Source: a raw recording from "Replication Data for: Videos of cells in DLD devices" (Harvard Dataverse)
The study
The authors flow human MDA-MB-231 breast cancer cells in suspension through a deterministic lateral displacement (DLD) device, a post array designed to separate particles by size. The device drawing is marked "DC 16UM", inferred to mean a 16 µm critical diameter.

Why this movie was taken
The collection documents cells at the array entrance, the array exit and the outlet reservoirs. This field is the end of the array at the intermediate-cell outlet (upper) and small-cell outlet (lower); the large-cell outlet is a separate field, not known to be simultaneous. Grey is inferred to be transmitted light; the regular round objects are fixed posts. Green marks cells, as coloured by the authors; whether this is fluorescence or digital highlighting is not recorded. Flow is left to right. Yellow bars mark outlet boundaries. Scale bar 500 µm, about 4.1 µm per pixel. These are the first 200 of 500 frames, about 20 per second of playback; real frame interval and flow rate are unknown. Cells can move half a post spacing or more per frame, so following individuals is uncertain. The source is compressed video, and the right side is dim. No treatment or stimulus is recorded.

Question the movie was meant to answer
Where across the end of the array do cells travel, and which outlets do they enter?

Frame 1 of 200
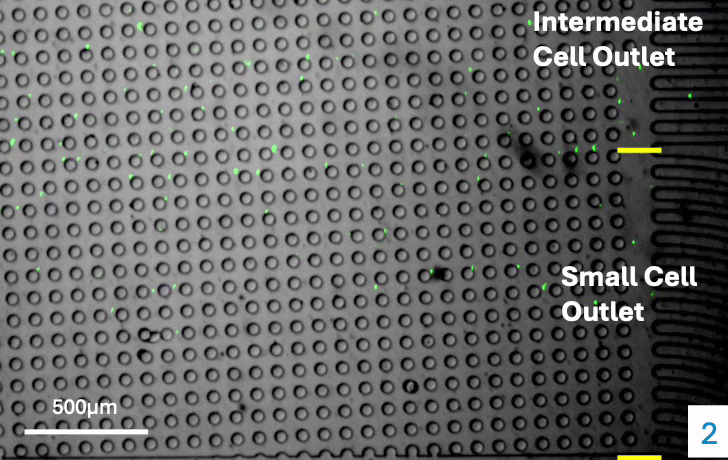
Suspended MDA-MB-231 breast cancer cells are being carried through the last stretch of a post array that converts cell size into sideways position. These cells normally adhere and crawl, but in suspension they round up and the flow moves them. In DLD devices generally, a cell smaller than the critical diameter (here probably 16 µm) follows the streamlines and zigzags between posts. A larger cell cannot fit within the slow stream beside each post, so it is bumped along the tilted post rows. Here the rows climb downstream, so bumping should carry larger cells toward the intermediate outlet and beyond. Suspended MDA-MB-231 cells are commonly reported at about 15–20 µm, so this population may straddle the cutoff, and deformation could make a soft cell behave as a smaller one.

The cells are already spread across the array, mostly single and many close to post edges, as expected for bumping, though one frame cannot show their paths. They are densest upstream in the upper half and nearly absent along the bottom wall. Several have reached the intermediate outlet and a few the small-cell side, so both routes appear to be in use. A few larger patches may be big cells or doublets; cell size and viability cannot be judged here. The movie will test whether this distribution persists.

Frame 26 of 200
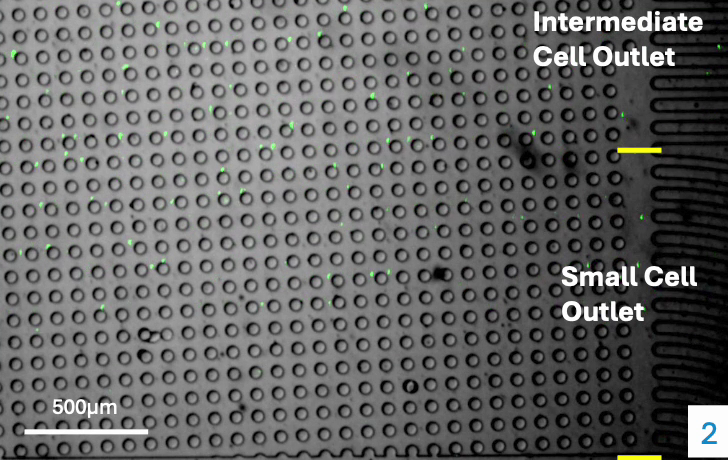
The flow keeps replacing the cells in this stretch, yet their spread across the array barely changes. Most still travel through the upper half and middle, and the lowest part, along the bottom wall, stays almost empty. Persistence through this turnover suggests that a steady sorting pattern, rather than a chance group, produces the distribution. Cells sent upward over the long array upstream would leave such a depleted strip, though where they entered could contribute.

Many cells sit against the upper shoulders of posts, where bumping would place them on these rising rows. No cell clearly stays on one post, so firm adhesion is not evident over this interval. Arrivals are uneven, with a looser group entering around frame 18.

Cells continue to reach both outlets. Those on the small-cell side leave mainly through its upper portion, so some may be partly displaced cells near the cutoff, or soft cells bumped inconsistently; individual paths cannot settle this.

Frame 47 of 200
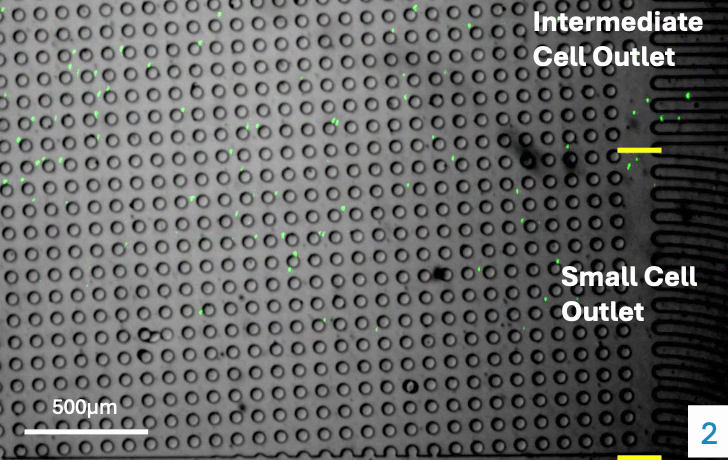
The array is delivering cells in separate lanes between the post rows right at the drawn boundary between its two outlets. Around frames 37–43 a loose group nears this boundary. The four cells in the two lanes above it leave the last posts by frames 44–45 and bend upward toward the intermediate channels, and by frame 47 two of them are inside a channel. Two more cells leave in the first lane below the boundary; at frame 47 they lie just under it in the open gap but are also rising, so they should not be counted as small-cell cells. Which outlet a near-boundary cell takes may therefore depend on how the flow leaves the posts as well as on displacement within the array.

Supply remains uneven: a fresh batch enters through the upper half by frames 43–47, while few cells enter below it. Other cells approach the middle of the small-cell outlet, so its use is not confined to the boundary, yet the bottom strip stays empty. Many of the lowest cells give small, faint marks, which would fit smaller cells being displaced less, but focus or dim lighting could do the same.

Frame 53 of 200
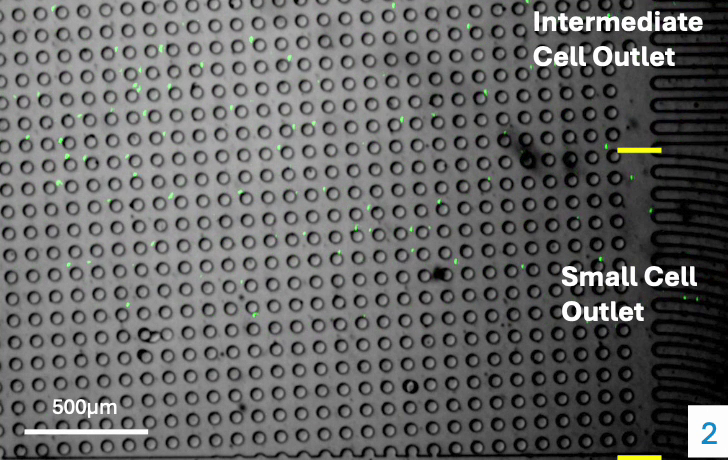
Cells in this stretch appear to differ in how strongly the posts displace them, though only longer paths can show it. One brighter cell in the middle of the array advances a little over two posts, and a cell lower down covers a similar distance almost level. Each cell bobs up and down around every post by more than the rows rise over two posts, so short paths like these cannot separate bumping from zigzagging. A better case is a cell in the lowest occupied lanes, which can probably be followed from about frame 22 to 49 over some seventeen posts. It rises only about a fifth as much as the rows, as expected if it drops back between posts, and it may be smaller or softer. Several cells move in short and long steps, consistent with slowing near posts and speeding through gaps, and none is clearly held.

The upper batch moves downstream still loosely grouped. The pair that had left just below the outlet boundary rises past it, and a cell lies in the lowest intermediate channel by frame 49. A separate pair lies within the small-cell channels, so both outlets are in use, but this interval is too brief to show a shift in preference. The bottom strip stays empty.

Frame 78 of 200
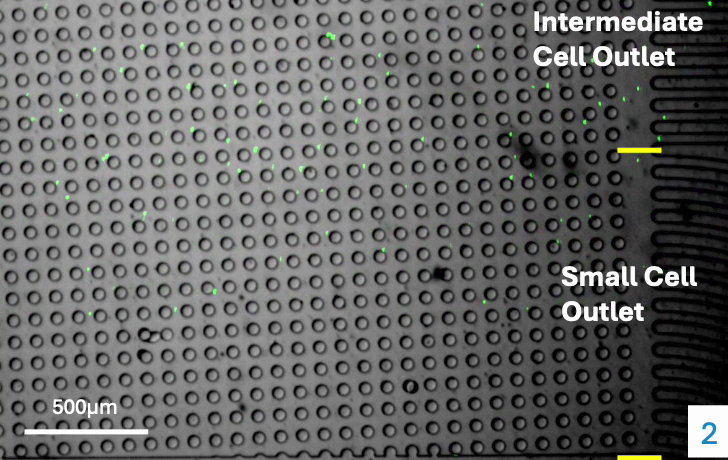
The array is carrying its batches through at nearly constant sideways position, so the outlet in use depends on which batch is arriving. Around frames 61–70 most arrivals come from the middle of the array and enter the small-cell side. By frame 78 the intermediate outlet has refilled, with several cells at and just inside it and one just below the boundary. This weakens any reading of the earlier clearing as a change in preference.

The upper batch holds together as it crosses the upstream half, and its members climb gently. One bright cell can be followed from about frame 70 to 78: it advances roughly four posts and rises at about the tilt of the rows, which fits sustained bumping. A larger, lobed patch near the top of the array by frame 78 may be a doublet, which would be displaced like a bigger particle, or simply touching neighbours. The bottom strip stays empty, and no cell appears firmly stuck.

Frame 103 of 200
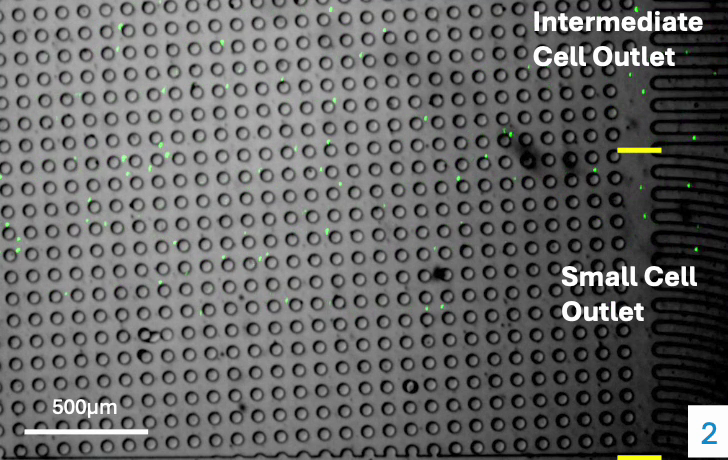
Cells that arrive touching are being pulled apart along the flow while keeping almost the same sideways course. A close pair in the upstream upper half at frame 78 is two separate cells by frame 82. They probably remain traceable to frame 103, about nine posts on and more than a post spacing apart, each having climbed at roughly the tilt of the rows. This is the longest support so far for sustained bumping. The pair was therefore loosely associated, so multi-lobed patches should not be assumed to be lasting doublets. A compact group near frame 99 likewise looks looser by frame 103.

Small differences in time spent in slow fluid beside posts could separate neighbours. A lower pair seems to move roughly three times faster with less climb, which fits less bumping, though a different height in the channel could also explain it.

By frame 103 both outlets are receiving cells, the small-cell side still through its upper half, and the bottom strip remains empty.

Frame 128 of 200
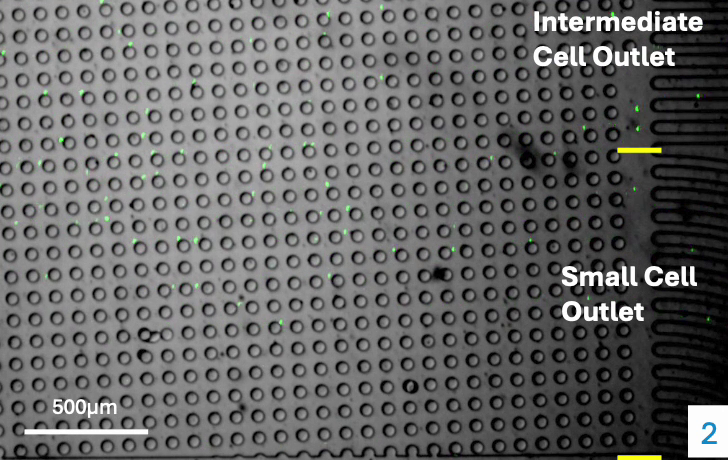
The array is carrying neighbouring cells forward at nearly the same speed, so a new batch crosses the upstream half almost in formation. It enters the upper half around frame 111 as a loose line across the flow. By frame 128 it has advanced five to six posts, with little change in its spread across the rows and a slight climb close to the row tilt. That fits several cells of similar effective size being bumped in parallel lanes.

A separate pair near mid-array can probably be followed for about seven posts from frame 107. Its members separate slightly, then draw closer while climbing along the rows. My earlier statement that touching cells are pulled apart was therefore too general: spacing along a lane fluctuates, probably because cells slow near posts and speed up in gaps.

Both outlets still receive cells. At frame 128 two sit just above the boundary and one just below, with others in both sets of outlet channels. The bottom strip stays empty, and there is no clear sign of lasting adhesion.

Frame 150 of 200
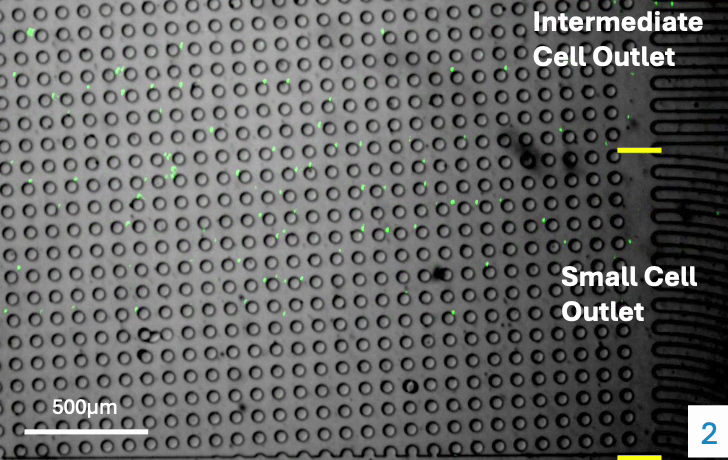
The array is now receiving its densest delivery so far, yet sideways order survives the crowding. The line of cells noted earlier has advanced roughly seven to eight posts; its probable members have kept their order across the flow, and each has climbed by a similar small amount. That extends the evidence for parallel bumped lanes, though matches between frames remain probable rather than certain.

Within a lane, spacing still changes: one upper pair draws from nearly two post spacings to about one as it moves, supporting cells slowing near posts.

The cells behind arrive in tighter groups. Several that were separate around frame 143 gather into a loose cluster by frame 150, and a large bright patch enters near the top. These could be transient crowding or true aggregates, which would be displaced as larger particles.

Cells pass just below the boundary around frames 139–143, and by frame 150 others reach both outlets. The bottom strip stays empty, so higher supply has not visibly spilled cells there.

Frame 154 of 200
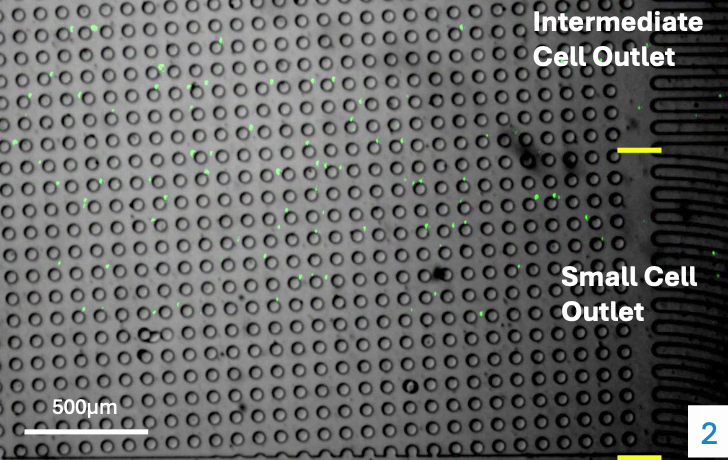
Tight cell groups in this crowded delivery mostly prove to be passing encounters rather than lasting aggregates. The loose cluster seen at frame 150 opens within a frame or two into separate cells that continue forward, and the large patch near the top appears to resolve into two cells about one post apart by frame 154. One compact, two-lobed patch stays together for about two posts, so a true doublet or a single large cell remains possible there.

Cells probably meet because they travel at different speeds. One cell, likely from the cluster, advances roughly one and a half posts per frame and passes a bright cell covering about half a post per frame. It still climbs close to the row tilt, so the earlier suggestion that fast travel fits less bumping looks too simple. Height in the channel or distance from the posts could set speed instead.

Both outlets' channels contain cells, and the bottom strip remains empty.

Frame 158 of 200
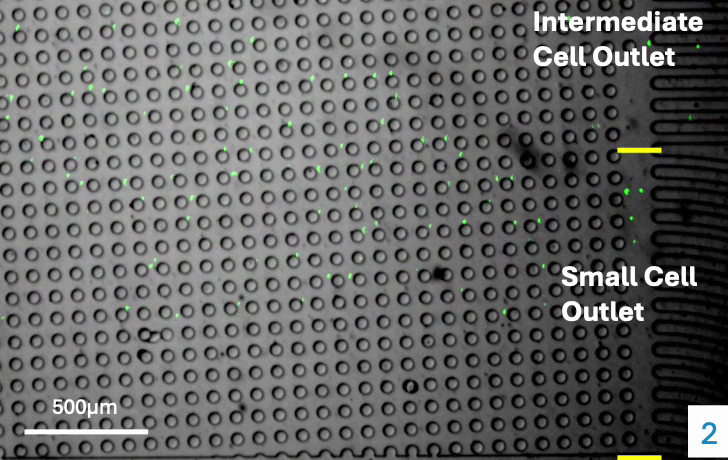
The array is releasing cells that still appear to be bumped into the small-cell side, so outlet choice does not directly report migration mode. A bright pair about two post rows below the boundary can be followed for roughly four posts, climbing close to the row tilt until it leaves the last posts at frame 158. These cells probably entered too low, or began bumping too late, to cross the boundary. Two slower cells below them also exit, on nearly level courses. A fainter pair appears to reach the last posts just above the boundary, and other cells lie in or beside the intermediate channels, so both outlets remain in use.

Upstream, three cells in one upper lane advance in order for more than three posts, supporting parallel bumping. A compact patch above them stays together for about three posts, which fits a large cell or a true doublet. The bottom strip stays empty.

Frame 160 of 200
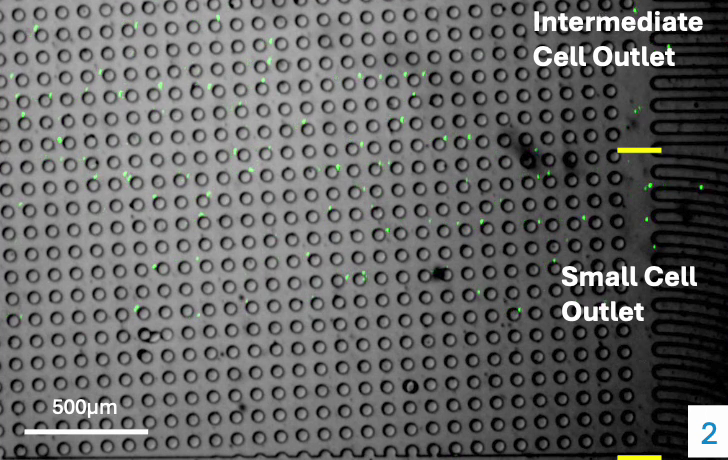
Beyond the last posts, the cells are steered by flow fanning into the outlet channels, so their course here no longer reports bumping. The faint pair just above the boundary leaves the array and bends upward more steeply than the rows, toward the intermediate channels, with nothing left to bump it. The two slower cells on the small-cell side approach their channel mouths level or dipping slightly.

The bright small-cell pair is drawn apart: its leader probably accelerates into a channel while its partner lags beside a divider, widening their gap from under one post spacing to more than two. They were therefore neighbours, not a bound doublet.

Inside the array, one cell just below the boundary probably advances over three posts while two cells just above it cover about one, all climbing near the row tilt. This again separates speed from displacement. Another pair lower down merges visually, then separates. The bottom strip stays empty.

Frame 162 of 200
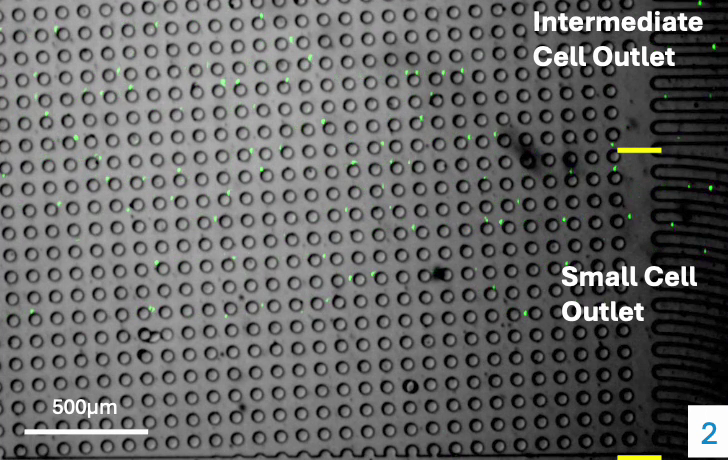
The array is delivering close neighbours on either side of the drawn outlet boundary, but their outlets are not yet decided. Three cells were within about one post row near the end of the array at frame 160. By frame 162 one probably reaches the last posts just above the boundary and another just below it, each after roughly three posts of travel with a slight climb. The third covers about half that distance, so speed varies separately from sideways position. A fainter cell ahead of them, in the gap just below the boundary at frame 160, probably lies in the lowest intermediate channel by frame 162, so leaving below the boundary need not mean the small-cell outlet.

Past the posts, flow completes the sorting. The faint pair seems to enter one intermediate channel, stretched to about two posts apart as its leader accelerates. The two slower small-cell exits enter separate channels on gently falling courses, confirming their outlet. The cell lagging beside a divider also passes in, so it was not caught.

Lower in the array, one cell advances only about a quarter post and dips slightly, probably in slow fluid near a post, though brief adhesion is possible. The bottom strip stays empty.

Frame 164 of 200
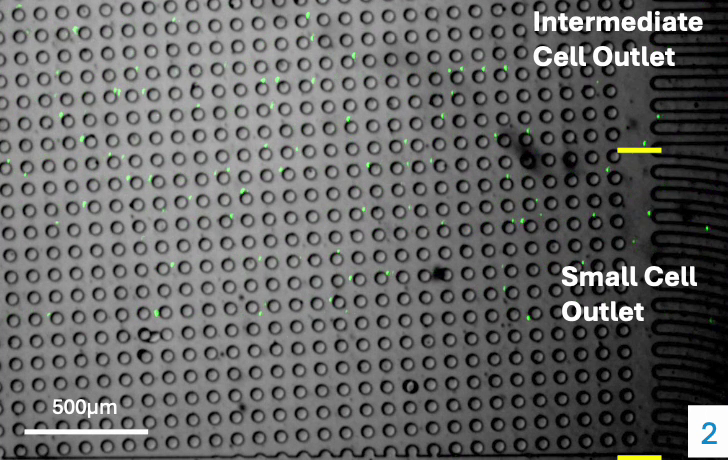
The side of the drawn boundary on which a cell leaves the posts does not by itself give its outlet. The cell that left just below the boundary bends upward in the open gap and by frame 164 probably lies just above it, while its neighbour reaches the mouth of the intermediate channels. Flow fanning toward the channels may therefore bring both to the intermediate outlet. The third cell now reaches the last posts just below the boundary. A small-cell exit slows as it nears a divider, probably entering the slow fluid ahead of it.

Within the array, four upper cells advance about two posts in order, extending the parallel-lane pattern. A pair behind them merges visually at frame 163, then reopens to its earlier spacing, as expected if cells pause at posts.

Lower down, one cell stays on a post's upstream face throughout while its neighbour moves on. Flow stagnates there, so a brief stall is likely, though adhesion is possible.

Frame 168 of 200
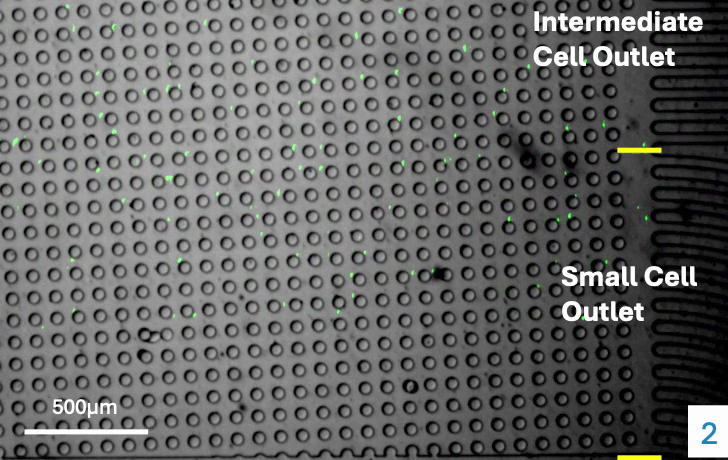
The gap beyond the last posts probably carries another near-boundary cell into the intermediate stream. The third member of the earlier trio leaves just below the boundary, then bends upward in the open gap until it lies just above it at frame 168. Lower down, another exit stays nearly level, and the two earlier small-cell exits go into their channels. Flow therefore seems to fan about a level a few post rows below the drawn boundary rather than about the boundary itself, adding to whatever the posts achieved.

Inside the array, two cells above the boundary keep a similar spacing while advancing over three posts and climbing. A pair below covers only about two, its gap widening and narrowing every frame, as expected if each cell pauses at posts in turn.

The cell on the post's upstream face lingers while others pass, but it is not fixed: it creeps by about a sixth of a post spacing, forward and up toward the post's upper shoulder. Such creep fits a cell pressed into the slow stagnating flow and sliding over the post, as bumping predicts, better than firm adhesion. The bottom strip stays empty.

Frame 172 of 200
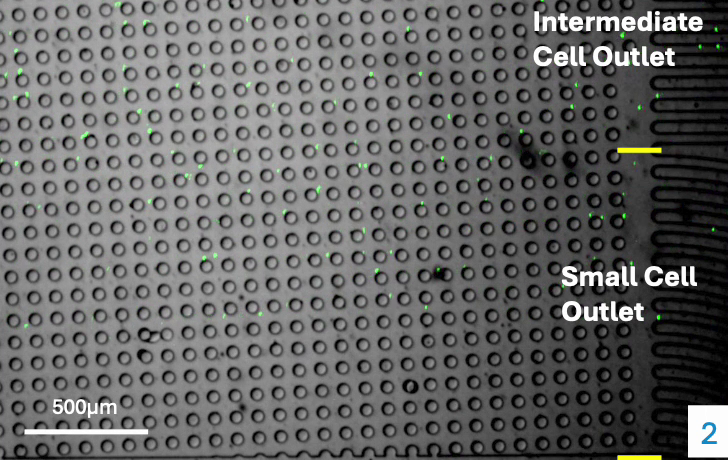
The array is feeding near-boundary cells into the intermediate outlet. Two cells just above the boundary leave the last posts and bend upward until, at frame 172, one is at a channel mouth and the other close behind. The earlier trio's third member probably enters the channel just above the boundary, confirming its upward detour. Another cell, just below the boundary, is rising in the gap, but its outlet is undecided.

Upstream of this exit, two cells a row apart advance over three posts in step, climbing near the row tilt, as parallel bumping predicts. On the small-cell side, a trailing cell nearly catches the one ahead, closing about two post spacings to half. Farther upstream, another gains on a slower neighbour with almost no climb, a path too short to call zigzagging because cells bob around each post.

The cell that had stalled on a post's upstream face slips over the top of that post at frame 169 and by frame 172 has reached the next post. The stall was therefore a pause in slow fluid that ended in a bump, with no lasting adhesion. The bottom strip stays empty.

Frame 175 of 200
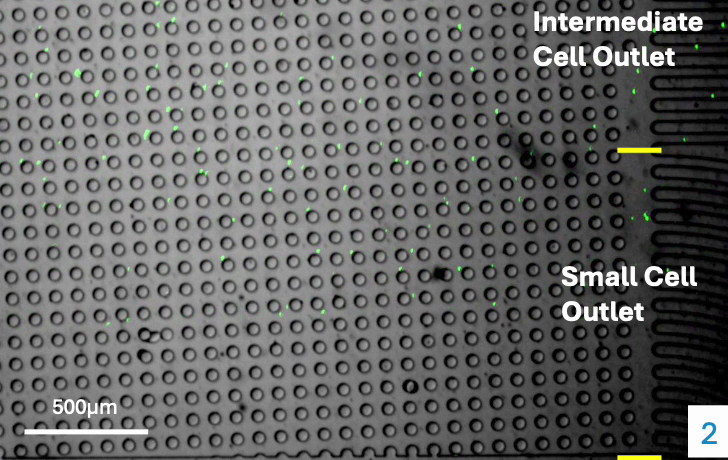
Flow in the gap beyond the last posts is adding to the displacement the array produced. Two upper cells, one row apart, advance about a post per frame with a gentle climb. Once they leave the posts around frame 174, they slow and rise much more steeply, still about a row apart. The cell left undecided just below the boundary also rises, and by frame 175 it probably lies in the lowest intermediate channel, another near-boundary exit diverted upward.

On the small-cell side, the leading cell slows as it nears the channel mouths, and a follower closes from about one post spacing to apparent contact. Slower fluid ahead of a divider could explain this without cell adhesion.

Inside the array, one cell just above the boundary overtakes a fainter cell a row below, though both climb, again separating speed from displacement. Upstream, a compact bright patch crosses about three posts without opening. It looks nearly level over this stretch, but followed from its entry near frame 168 it has covered about six posts at the row tilt. That fits bumping of a large cell or doublet, with the level stretch produced by its bobbing around posts. The bottom strip stays empty.

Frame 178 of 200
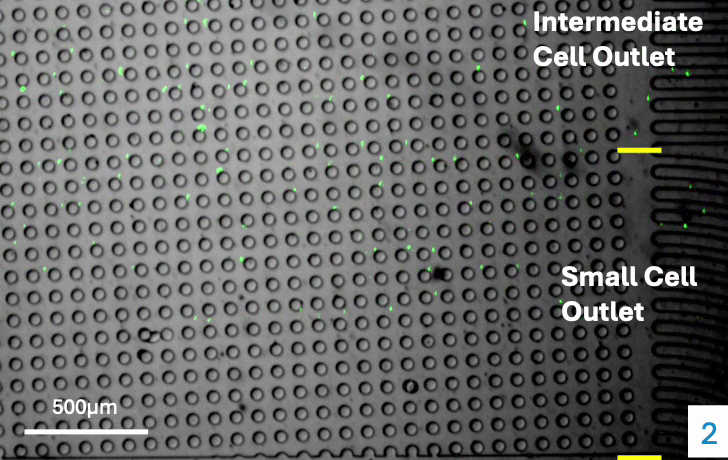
The channel dividers make the final choice for cells arriving together on the small-cell side. The two cells that looked in contact at frame 175 part by frame 176 on either side of one divider and accelerate into neighbouring channels, so the contact was not lasting adhesion. A third cell slows to under half a post per frame near the divider's nose, then follows the lower partner in, consistent with stagnating flow there.

Above the boundary, fanning flow continues to add displacement. Two exits, one leaving almost level with the boundary, move forward more slowly and climb far more steeply once past the posts. The earlier upper pair loses its one-row separation and probably enters the same intermediate channel, so lane order need not survive the gap.

Inside the array, a cell advances nearly three posts at the row tilt, consistent with bumping. Farther upstream, a rear cell probably catches a slower one, making a larger patch by frame 178; whether they bind is unresolved. The bottom strip stays empty.

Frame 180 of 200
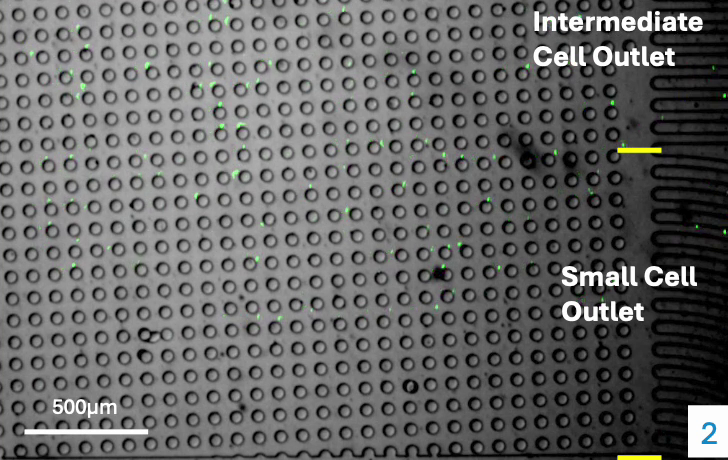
The crowded upper stream is showing that contact between cells can be brief. The larger patch formed by frame 178 opens at frame 179 into two parts that sit just under a post spacing apart by frame 180, so that rear cell probably touched its neighbour without binding. A second pair nearby merges visually at frame 179 and reopens, as expected if cells take turns slowing at posts.

Farther upstream, a bright cell advances nearly three posts near the row tilt, overtaking a fainter one that covers under one post and dips. The dip would fit a zigzag step, but two frames cannot establish it. A low pair covers about three posts with roughly half the row climb, so fast travel again does not predict displacement.

At the exit, one cell rises from about the boundary to just above it while leaving the posts, and another bends steeply into an intermediate channel mouth. The small-cell leader and follower continue along their channel. The bottom strip stays empty.

